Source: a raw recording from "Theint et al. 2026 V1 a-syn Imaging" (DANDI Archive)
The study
Lewy body dementias involve alpha-synuclein aggregates in cortical neurons and impaired visual perception. Thy1-jRGECO1a mice were injected in primary visual cortex (V1) with alpha-synuclein pre-formed fibrils, which seed aggregates, or a control solution, then imaged awake through a cranial window over the following months, with spontaneous and grating-viewing sessions.

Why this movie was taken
One of many recordings made to compare neuronal activity between treatments and over time; not chosen for its content. Awake, head-fixed mouse 308, 4 months after injection (fibrils or control: not stated), in front of a black screen with no visual stimulus, V1 at 200 µm depth. Two-photon imaging of jRGECO1a, a red calcium indicator that brightens when neurons and their processes fire; it does not report aggregates. Left: fluorescence, fixed contrast. Right: same field, dF/F against each pixel's 30th percentile, black 0% to white +68%, smoothed; faint flickering grain is photon noise. Pixels 1.1 µm. Excerpt of 600 of 3000 raw frames (10 Hz), four averaged per frame: 150 frames, 0.4 s apart, 0 to 59.6 s. Rigidly aligned; motion in depth remains; bleaching uncorrected. Single plane; brief events are blurred by averaging.

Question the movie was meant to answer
Is there spontaneous calcium activity in this field, and if so where, when and how strongly?

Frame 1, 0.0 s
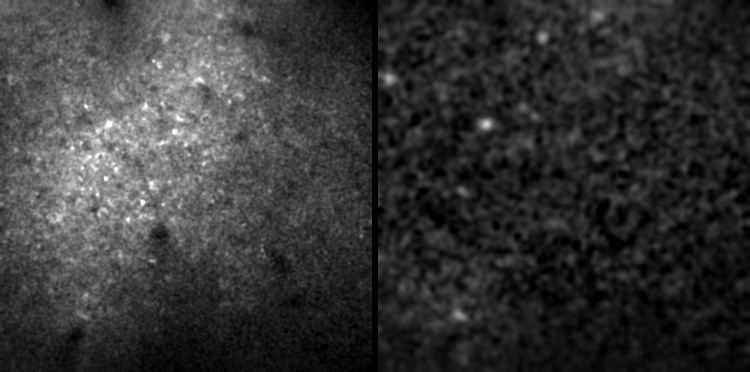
This field is layer 2/3 of awake mouse visual cortex, where pyramidal neurons and their interlaced dendrites and axons form a local network that stays active even without a visual stimulus. When a neuron spikes, voltage-gated channels admit calcium, which binds jRGECO1a and brightens it. In other work on anaesthetized Thy1-jRGECO1a mice, V1 signals halved within about 0.11 to 0.18 s [PMC6181368], so a brief burst can rise and vanish within one or two of these averaged frames. Thy1 drives expression mainly in excitatory projection neurons, and the indicator is kept out of the nucleus, so an active soma may show as a ring. The diffuse glow is probably mostly neuropil, and the dark gaps are probably blood vessels, nuclei or unlabelled cell bodies. The small bright puncta may be processes, or indicator trapped in lysosomes, which is known for jRGECO1a and does not respond to firing [PMC4846379].

The recording asks how much these neurons fire spontaneously. In other work, fibril seeding raised spontaneous activity in layer 2/3 of somatosensory cortex [PMC8643497], but this animal's treatment is unstated and aggregates are not visible here.

At this moment the network is mostly quiet, with sparse local activity. One compact site in the upper-left part of the tissue is well above its own baseline, and a few weaker ones are scattered around it. The neuropil is only slightly and evenly above its baseline, which uncorrected bleaching could explain. The strongest site is probably a small soma or a thick process; its decay is still unseen.

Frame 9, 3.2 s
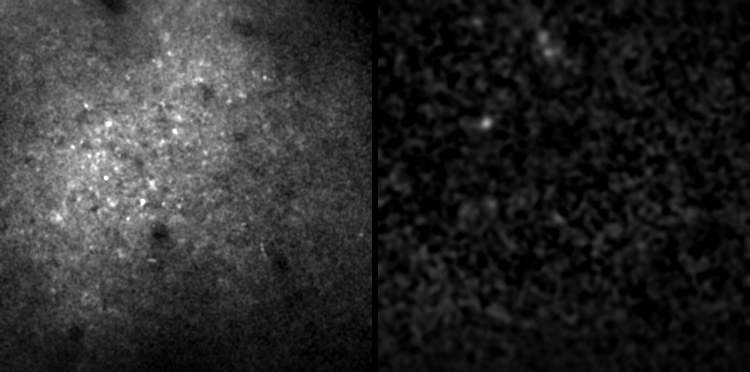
The network stays mostly quiet, with flicker at a few small sites and one brief, weak rise of the neuropil. At 1.6 s jRGECO1a is about 4 to 7% above baseline in every part of the tissue, with the left-edge and upper-left sites up and a site at the top edge strongest; the diffuse rise is gone by 3.2 s. Weak shared input could do this.

The upper-left site does not decay once: it weakens by 0.4 s, is lost at 1.2 s, returns by 1.6 s, peaks near 2.0 s, dims at 2.8 s and is strong again at 3.2 s. A second site, nearer the centre, is strongest at 0.8 to 1.2 s, when the first is weak or missing, and partly returns at 2.4 s. The steady puncta beside them keep their brightness and position throughout, so a depth shift is not needed to explain the swapping; repeated short bursts in two separate neurons or processes fit better.

The upper-left site coincides with a persistent bright punctum. Trapped, unresponsive indicator should not vary like this, so a small soma or process lying on the punctum is likelier, although firing remains unproven.

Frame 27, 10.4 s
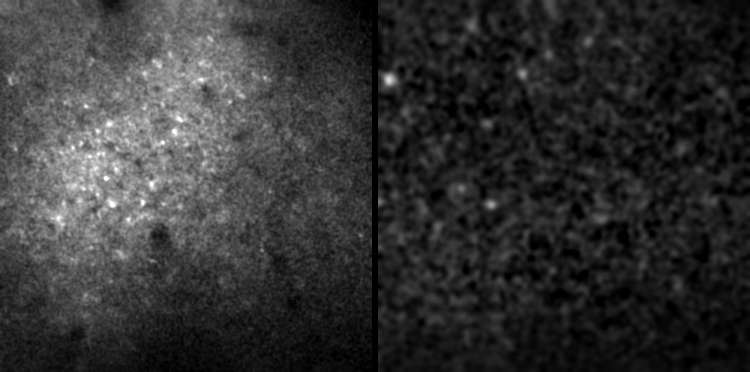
One neuron probably fired a brief burst here. At 4.4 s a small, persistent ring-like body just above the dark gap in the centre-left tissue, probably a soma, fills in and stands out sharply; it is still bright at 4.8 s and near baseline by 5.2 s, leaving its ring in view. A fall while the structure stays visible fits jRGECO1a decay, and nearby puncta and neuropil do not brighten with it.

Sparse, single-site activity then continues. A compact body in the upper-right tissue brightens at 7.2 s and fades by 7.6 s, with a weaker site in the right tissue, and a site in the upper tissue is up at 8.4 s. None persists, as expected for a fast indicator reporting short bursts.

By 10.4 s several separate sites are up together, the strongest a ring-outlined body at the left edge, probably a soma, with the upper-left punctum weakly back. Neuropil rises at the same moment by about 3 to 5% in all parts of the tissue, while the steady puncta stay in place and are only slightly softened. Weak shared input reaching several cells is therefore likelier than a change of focal depth; a little brain motion may accompany it.

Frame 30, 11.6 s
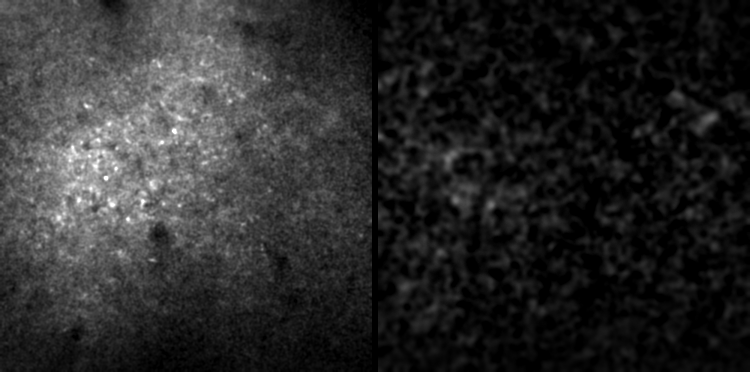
The small shared rise fades here, and the left-edge cell decays with it. Its ring stays bright through 10.8 s, falls by about half at 11.2 s and is nearly lost at 11.6 s. Because jRGECO1a is dim at rest and kept out of the nucleus, an active soma appears as a ring and then merges into the neuropil, so the ring's disappearance is itself expected of calcium decay. The steady puncta keep their brightness and almost none is lost, which argues against a slide in depth and strengthens the case that this cell fired.

By 11.6 s, the compact sites have given way to weak, broader signals: an arc bordering a dark gap in the centre-left tissue, where the neuropil stays about 4% up while other regions are back at or below baseline, and two patches in the upper-right tissue. The arc may be locally active neuropil around an unlabelled cell body or vessel, and the upper-right patches could be stretches of an active dendrite, but both have only just appeared. There is no sign of a synchronous network event.

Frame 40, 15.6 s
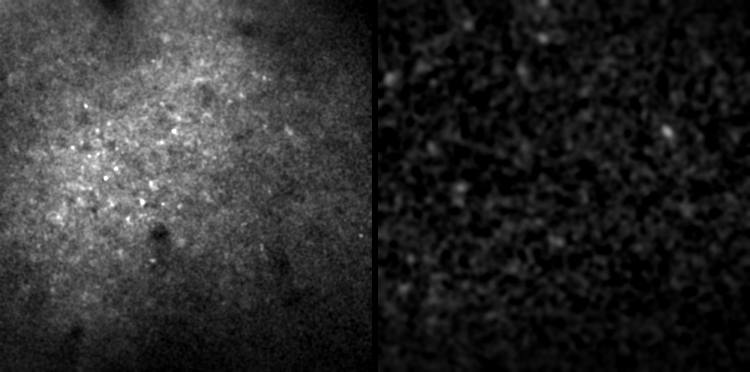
Sparse, local activity probably continues here, with individual processes or small cell bodies lighting up one after another, until several rise together at 15.2 s. The arc and upper-right patches are gone by 12.4 s, so the active-dendrite idea gains no support. At 12.8 s two neighbouring sites near the upper-right edge rise. The stronger fades by 13.6 s, flickers up again at 14.0 s, and both are gone by 14.8 s, while a crescent near the centre brightens from 13.2 to 13.6 s.

A compact, round structure in the centre-left tissue, already up at 10.0 to 10.8 s, is bright again at 14.8 s and lost at 15.2 s. Nearby puncta hold steady, and so short a flash is within the range of jRGECO1a decay in these mice, which favours a brief burst.

At 15.2 s the left-edge ring, a site in the left tissue and an oblique body in the right tissue brighten together, and the neuropil rises by about 2 to 5%. The puncta stay sharp, so this is probably weak shared activity rather than a focal shift. By 15.6 s the neuropil is nearly back to baseline, but the right-hand body is still strong and the left-edge cell still partly up.

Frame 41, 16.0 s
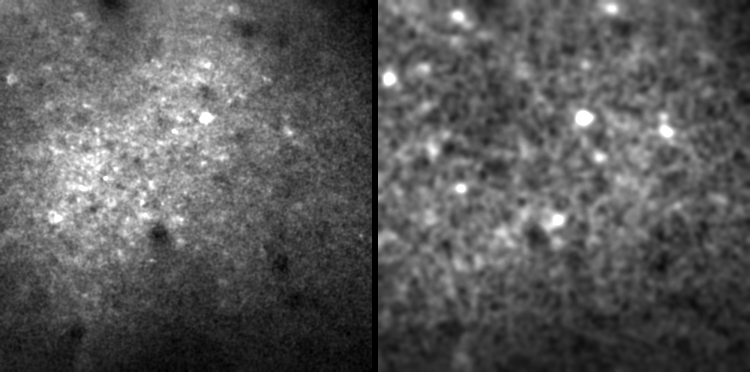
The network has probably entered its first strongly synchronous event of the excerpt: within 0.4 s, jRGECO1a rises by about 22 to 30% in every part of the tissue, while several compact sites brighten far above it. Neuropil signal pools many axons and dendrites, so a broad rise suggests shared excitatory input. Arousal or running is one possible source, but behaviour is not shown here, and in other work only about a quarter of layer 2/3 excitatory neurons in V1 responded to running in darkness [PMC5030095].

The strongest site, a rounded body near the centre that was inconspicuous at 15.6 s, is probably a soma firing a burst; it exceeds the display's ceiling, so its filled look and true peak cannot be judged. The oblique body to the right and the left-edge cell were already up at 15.2 s, when the puncta were still sharp, so some neurons led the wider rise.

The brain also moves: the steady puncta smear sideways and lose about a tenth of their height. Smearing would not raise all regions by a similar fraction, and trapped indicator does not brighten, so movement may distort individual sites but explains the broad rise less easily than calcium does.

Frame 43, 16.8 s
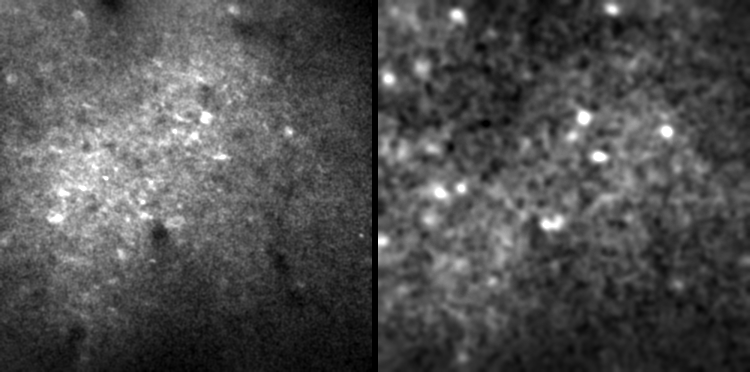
The synchronous event is still near its height, but its regions begin to separate, with some elements declining as others rise. Neuropil falls most in the upper tissue, from about 22% above baseline to 13 to 15% in its left and centre, while the lower-left and central tissue stays 22 to 24% up. Input may have lasted longer there. A shift of focus is a weaker explanation, since the difference spans broad, nearly featureless neuropil.

The rounded body near the centre stays at the display's ceiling for 0.8 s, so its slight shrinkage does not yet show a decay. A short element just below and to its right brightens over the same interval. A site beside the steady punctum in the left tissue appears at 16.4 s and is strong by 16.8 s, and a second body, low on the left edge, rises by 16.8 s, so these neurons or processes were probably recruited later.

Brain movement is now at its strongest: the steady puncta are smeared and about a fifth lower, and roughly one in twelve is lost. A ring-like outline beside the dark central gap could therefore be a soma entering focus, but a ring is also how an active cell appears with this nucleus-excluded indicator.

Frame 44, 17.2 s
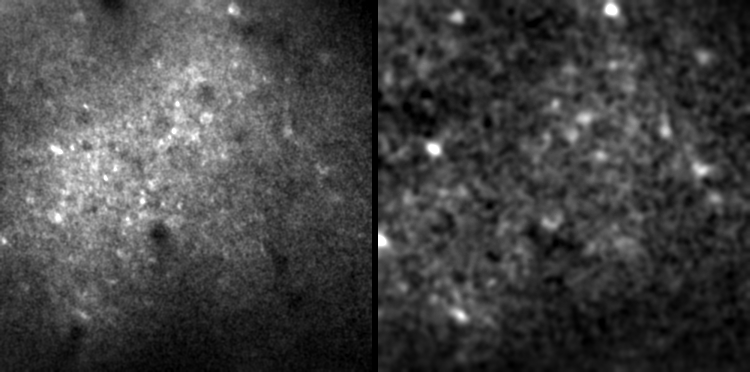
The network-wide rise is about half over: jRGECO1a in the neuropil is still 9 to 17% above baseline everywhere, least in the upper-left tissue and most in the centre, right and lower-left. A shared fall over about 1.2 s, slower than the indicator's own decay, suggests that synaptic drive fades rather than stopping at once.

Local sites fall faster. Within 0.4 s the left-hand pair disappears, the element below the central body nearly vanishes, and the two-lobed site by the dark gap shrinks to a faint cup. With a half-decay near 0.15 s in these mice [PMC6181368], independent calcium decay can do this, although the puncta are still blurred and about a fifth low, so movement contributes.

The central body has dropped below the display's ceiling and now shows as a ring with a dimmer centre, as expected of a soma whose indicator is kept out of the nucleus. This supports both a cell body and a falling calcium signal.

Sites newly bright in the left, lower-left and right tissue may be late-recruited cells or structures entering focus. The upper left-edge cell is decaying, while a different body, lower on the same edge, is at its brightest.

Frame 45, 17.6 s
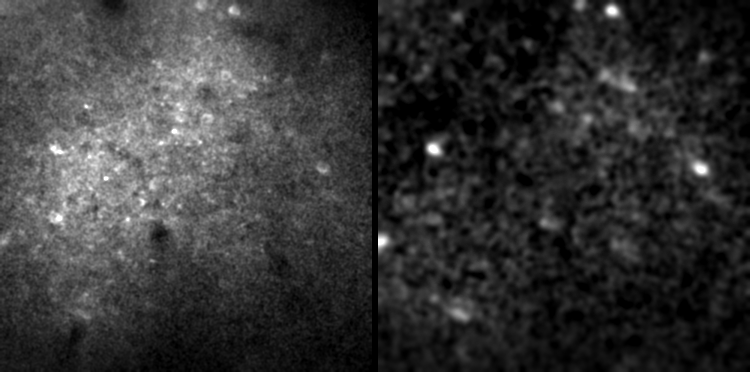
The synchronous event is fading but not over: jRGECO1a in the neuropil is near baseline in the upper-left tissue yet still about 5 to 11% up in the other regions, most in the right and lower-left. A broad fall from 22 to 30% within 1.6 s fits shared synaptic drive fading and calcium being cleared.

The ring-outlined central body, probably a soma, dims further while its outline stays visible. Loss of focus explains that poorly, so calcium decay is likely there. The cup beside the dark gap and the lower-left process also weaken, and the upper left-edge cell is close to rest.

Strong sites at the top edge, in the left tissue and low on the left edge persist, so they are not simply following the neuropil. The right-hand site is now a rounded, faintly ring-outlined body that has brightened stepwise since 16.8 s, probably a soma recruited late. An oblique pair of patches appears in the upper tissue beside a new ring. The steady puncta are recovering but remain about an eighth below their usual height, so structures moving into focus could still account for some of these.

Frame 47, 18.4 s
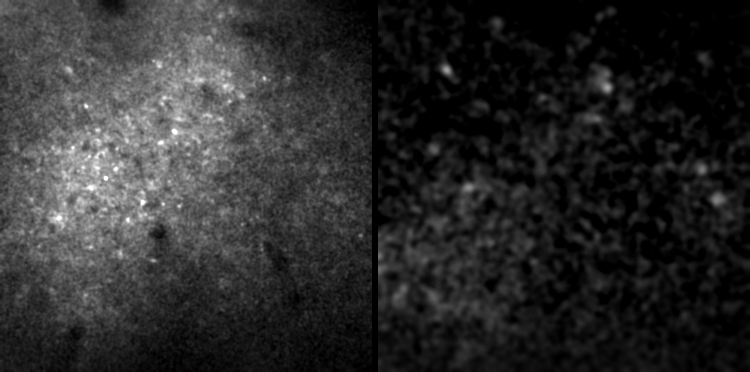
The network is returning to quiet, after a small second rise. At 18.0 s neuropil is still 4 to 11% up, slightly above 17.6 s in several regions, and the ring-outlined central soma brightens again before dimming, so it may have fired a last short burst. One member of the oblique pair, another ring-outlined body, also peaks at 18.0 s and is weak by 18.4 s. Because the steady puncta have nearly regained their height, these brief rises are more convincing than those at the peak of the movement.

The sites that outlasted the main rise are then lost within 0.8 s, and nothing of similar strength replaces them. The rounded body in the right tissue, probably a soma, falls in steps from bright to weak while focus recovers around it, as decaying jRGECO1a would. The body low on the left edge drops within 0.4 s, which is not too fast for the indicator in these mice.

By 18.4 s the neuropil is at or slightly below baseline across the upper tissue and retains an excess of about 8% in the lower-left tissue and 3 to 4% elsewhere. Input or calcium clearance there is probably slower than above.

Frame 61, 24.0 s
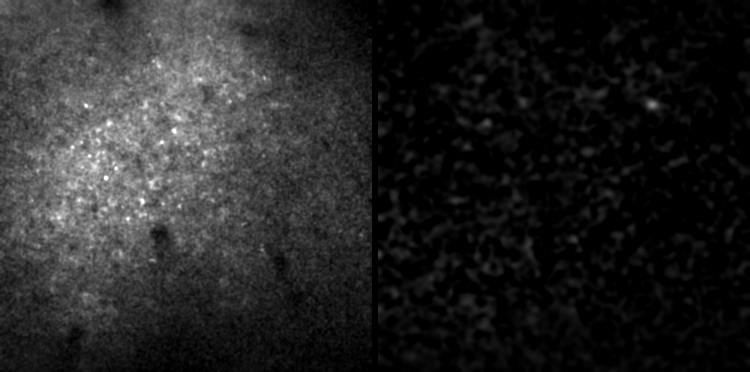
The network settles into a quiet stretch with a few brief, single-site bursts. The neuropil excess left in the lower-left tissue is gone by 19.2 s, and the steady puncta keep their usual brightness from here on, so a lack of strong sites reflects little firing rather than lost focus.

A compact structure beside the dark, rounded gap in the upper-central tissue stands out at 19.2 and 19.6 s, weakens at 20.0 s and is near baseline by 20.4 s, with a faint spot still visible. A structure that stays in view while its signal falls favours jRGECO1a decay in a small soma or process. As it fades, a site in the lower-left tissue flashes at 20.0 s and dims at 20.4 s. Activity is then lowest from about 20.8 to 22.4 s.

Two sites break the calm. An upper-right site is up at 22.8 s, weakens, and is up again at 24.0 s. A compact body in the upper-central tissue rises at 23.2 s, peaks at 23.6 s and is almost gone at 24.0 s, while its neighbours are unchanged, so brief local firing is likely there.

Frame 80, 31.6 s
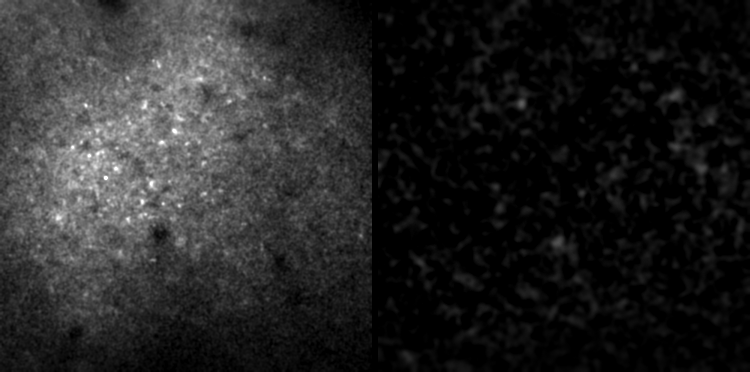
The network stays sparse, with small sites rising one at a time, apart from one brief shared rise. The upper-right site is gone by 24.4 s. At 25.2 s an elongated site in the left tissue is the strongest signal and fades by 25.6 s; a short burst in a process could do this.

The better candidate for firing is a round body in the upper tissue. It peaks at 26.4 s, is lost by 27.2 s, and returns weakly at 28.0 and 29.6 s with a faint ring-like outline, as expected of a soma that fires repeatedly while remaining in focus.

At 28.4 s neuropil rises by up to 7% for a single frame, in all but the right tissue, as the left-edge cell and sites in the left and upper tissue come up together. The steady puncta do not change, so weak shared input is likelier than movement. A compact site in the upper tissue is then briefly strong at 28.8 s.

Two upper-left sites up at 29.2 s coincide with persistent puncta, and one is up again weakly at 30.4 to 30.8 s and at 31.6 s; with the neighbours steady, small repeated bursts are plausible. At 31.6 s a rounded body beside the dark central gap, probably a soma, rises modestly; its decay is still unseen.

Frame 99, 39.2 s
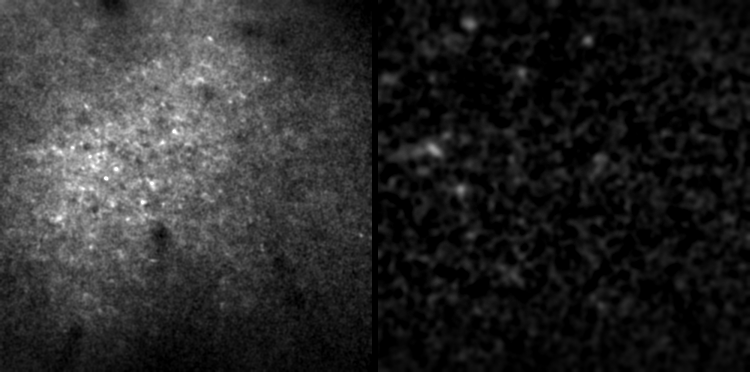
Several cells probably burst within about a second here, together with a slow, weak rise of the neuropil. The rounded body beside the dark central gap, probably a soma, peaks at 32.8 s, is still strong at 33.2 s and is back to baseline by 34.0 s. A body in the lower-left tissue climbs from 32.4 s to a strong peak at 33.2 s and dims at 33.6 s while the punctum beside it persists. The upper-left site follows almost the same course, again peaking at 33.2 s. Neuropil is 3 to 9% up across nearly all the tissue at 33.6 to 34.0 s and back by 35.2 s. Rises and falls over two or three frames among unchanged puncta fit shared input and jRGECO1a decay.

Single sites then follow: one in the upper-central tissue at 35.2 s, nearly gone by 35.6 s, and a ring-outlined body near the right edge that is up at 37.6 s and strongest at 38.8 s.

At 39.2 s sites at the left and top come up together, as they did weakly at 34.0 s and in part at 15.2 s, with neuropil 2 to 6% up. The puncta are slightly softened but almost none is lost, so joint activity with a little lateral motion is likelier than structures returning to focus.

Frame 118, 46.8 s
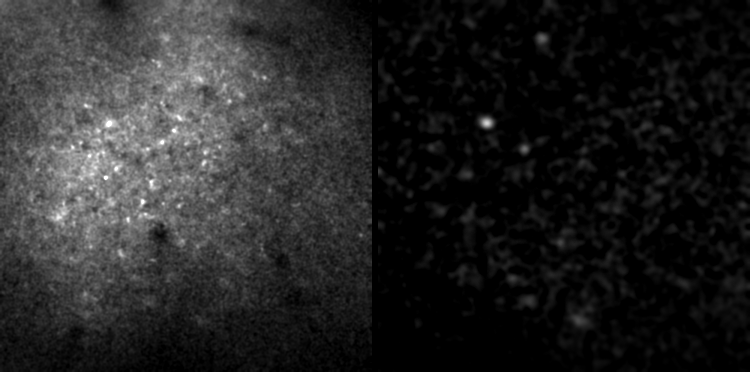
The network alternates between quiet and two brief shared rises, and one site then ramps up alone. The 39.2 s cluster is gone by 40.4 s. At 41.2 to 41.6 s a close pair right of centre brightens and is lost by 42.4 s; two parts of one active cell or dendrite could do this.

At 42.4 s neuropil rises by about 5 to 11% in every region and falls back within 0.8 s. At 44.0 s it rises again by 3 to 10%, most in a patch of the left tissue, while a body at the top edge flashes strongly for one frame. The steady puncta keep their positions and most of their brightness through both, so weak shared input is likely.

At 45.6 s the neuropil dips 3 to 6% below its running baseline in all regions, then recovers by 46.8 s. Puncta are unchanged, so this may be a lull in shared input, though a small loss of excitation light would look the same.

A compact structure in the upper-left tissue is faintly up at 45.6 s and climbs at each step to become the strongest signal at 46.8 s. A ramp at one place while its neighbours stay in focus favours repeated firing in a small soma or process; its decay is still unseen.

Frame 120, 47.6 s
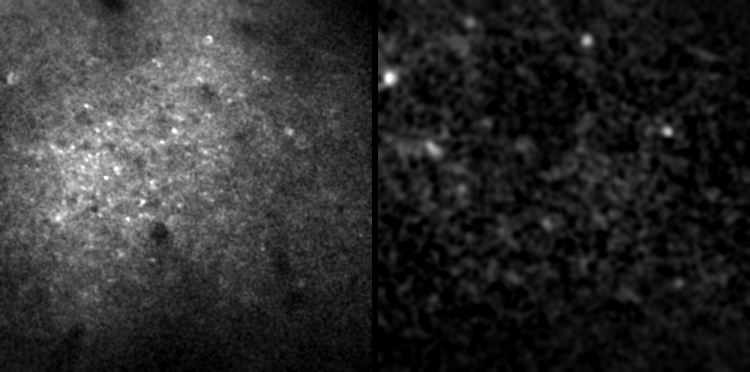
A second, weaker shared event begins here, and it recruits some of the sites that lit up around 16 s. By 47.6 s neuropil is raised by about 5 to 9% in every region. The left-edge cell, faint at 47.2 s, becomes the strongest signal as a ring-outlined body; the body in the right tissue strengthens, an elongated site appears in the left tissue, and a small site in the upper tissue brightens. The steady puncta are slightly smeared sideways, but essentially none is lost, unlike at 16 to 17 s, so these are probably the same cells firing again, with at most slight lateral motion. A ring is how a soma with nucleus-excluded jRGECO1a should look when active, and does not by itself mean a change of focus.

The upper-left candidate takes a separate course. It peaks at 47.2 s, after a ramp of about 2 s, and falls most of the way to baseline by 47.6 s, just as the others rise. That drop is within the fast decay reported for these mice [PMC6181368], and the neighbouring puncta remain, so a prolonged local burst that ended is the likelier reading.

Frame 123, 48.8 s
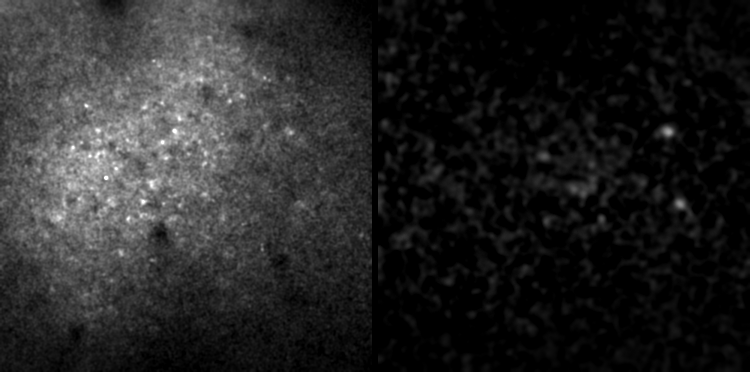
The weaker shared event peaks and ends here. jRGECO1a in the neuropil is 7 to 12% up in every region at 48.0 s, falls to 0 to 4% by 48.4 s, and is at baseline in the upper tissue by 48.8 s, with a slight excess in the centre. A fall this quick fits a fast indicator once input stops, and the steady puncta are unchanged, so movement is not needed to explain it.

The left-edge cell stays bright through 48.0 s, drops by more than a third at 48.4 s and merges into the neuropil by 48.8 s, a graded course expected of calcium decay. A two-lobed patch beside the dark central gap, like that at 16.8 s, peaks at 48.0 s and fades; the return of the same elements in both events suggests a recurring set of co-active neurons.

The small body in the right tissue also peaks at 48.0 s, outlasts the neuropil fall and dims stepwise to 48.8 s while still visible, as after a longer burst. A site below it rises from 48.4 s and is stronger at 48.8 s, its decay still unseen.

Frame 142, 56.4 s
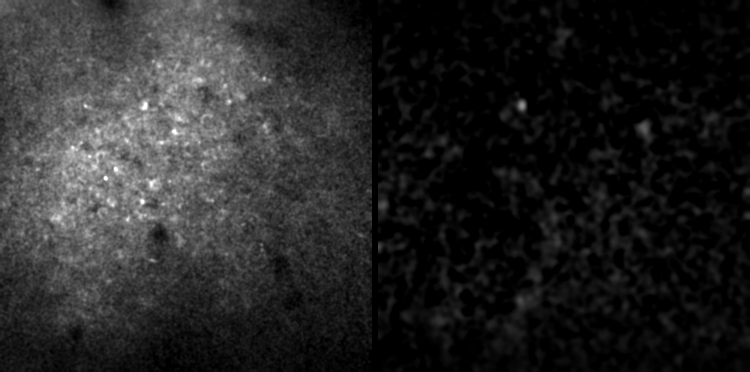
The network stays sparse, with single sites rising one after another and small groups rising together. The small body in the right tissue dims to 49.2 s, rises again to a peak at 50.0 s and is lost by 50.8 s, so it probably fired a second burst. A body in the upper-central tissue is strong at 49.6 s, and a site in the upper tissue at 50.4 s. The site below the right-hand body weakens by 49.2 s and is gone by 50.0 s.

At 51.6 to 52.4 s a site in the left tissue is strongest, with the left-edge cell and the right-hand body up at 52.0 s. The tissue is almost silent at 52.8 s, and several weak sites rise at 54.0 s. The left-edge cell then brightens strongly at 54.8 and 55.2 s, falls sharply by 55.6 s and is gone by 56.0 s. The puncta are steady throughout, so this is a transient of about a second in a soma that has repeatedly risen with shared activity.

By 56.0 s a compact upper-central structure, also active at 23.6 and 32.0 s, is rising and at 56.4 s is strongest. Its recurrence among steady neighbours favours renewed firing; its decay is unseen.

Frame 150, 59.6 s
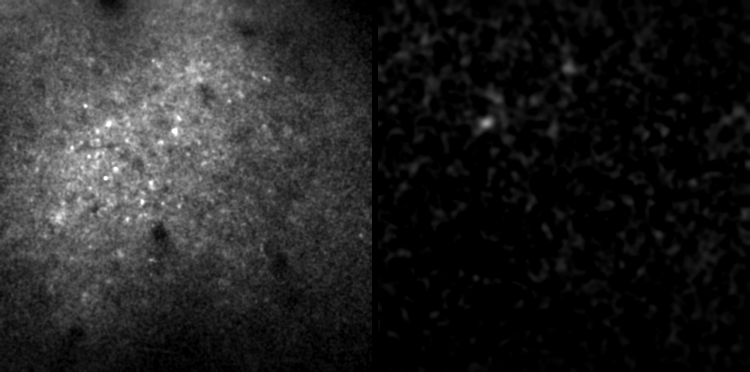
The network ends the excerpt sparsely active, with several probable local bursts and no repeat of the strong 16 s event. The upper-central structure left open at 56.4 s weakens at 56.8 s and is gone by 57.6 s, completing a rise and fall of about 1.5 s that fits a short burst. A site in the lower tissue is strong from 57.6 to 58.0 s and lost by 58.4 s, while the left-edge cell flashes for one frame at 57.6 s; both are within the fast decay of jRGECO1a.

At 58.4 s neuropil rises only in the upper tissue, by 6 to 8% at the left and centre, while the lower tissue is 2 to 3% below baseline. The puncta stay visible in both halves, so regional input is likelier than a tilted plane, though a slight tilt cannot be excluded. A compact body in the upper-left tissue lights up inside this patch, peaks at 58.8 s and fades by 59.2 s.

A body in the left tissue, the one that burst at 33.2 s, rises at 58.4 s, peaks at 58.8 s and dims by 59.6 s while the punctum beside it remains, a good candidate for firing. The upper-left punctum brightens again from 59.2 to 59.6 s; its decay falls outside the excerpt.

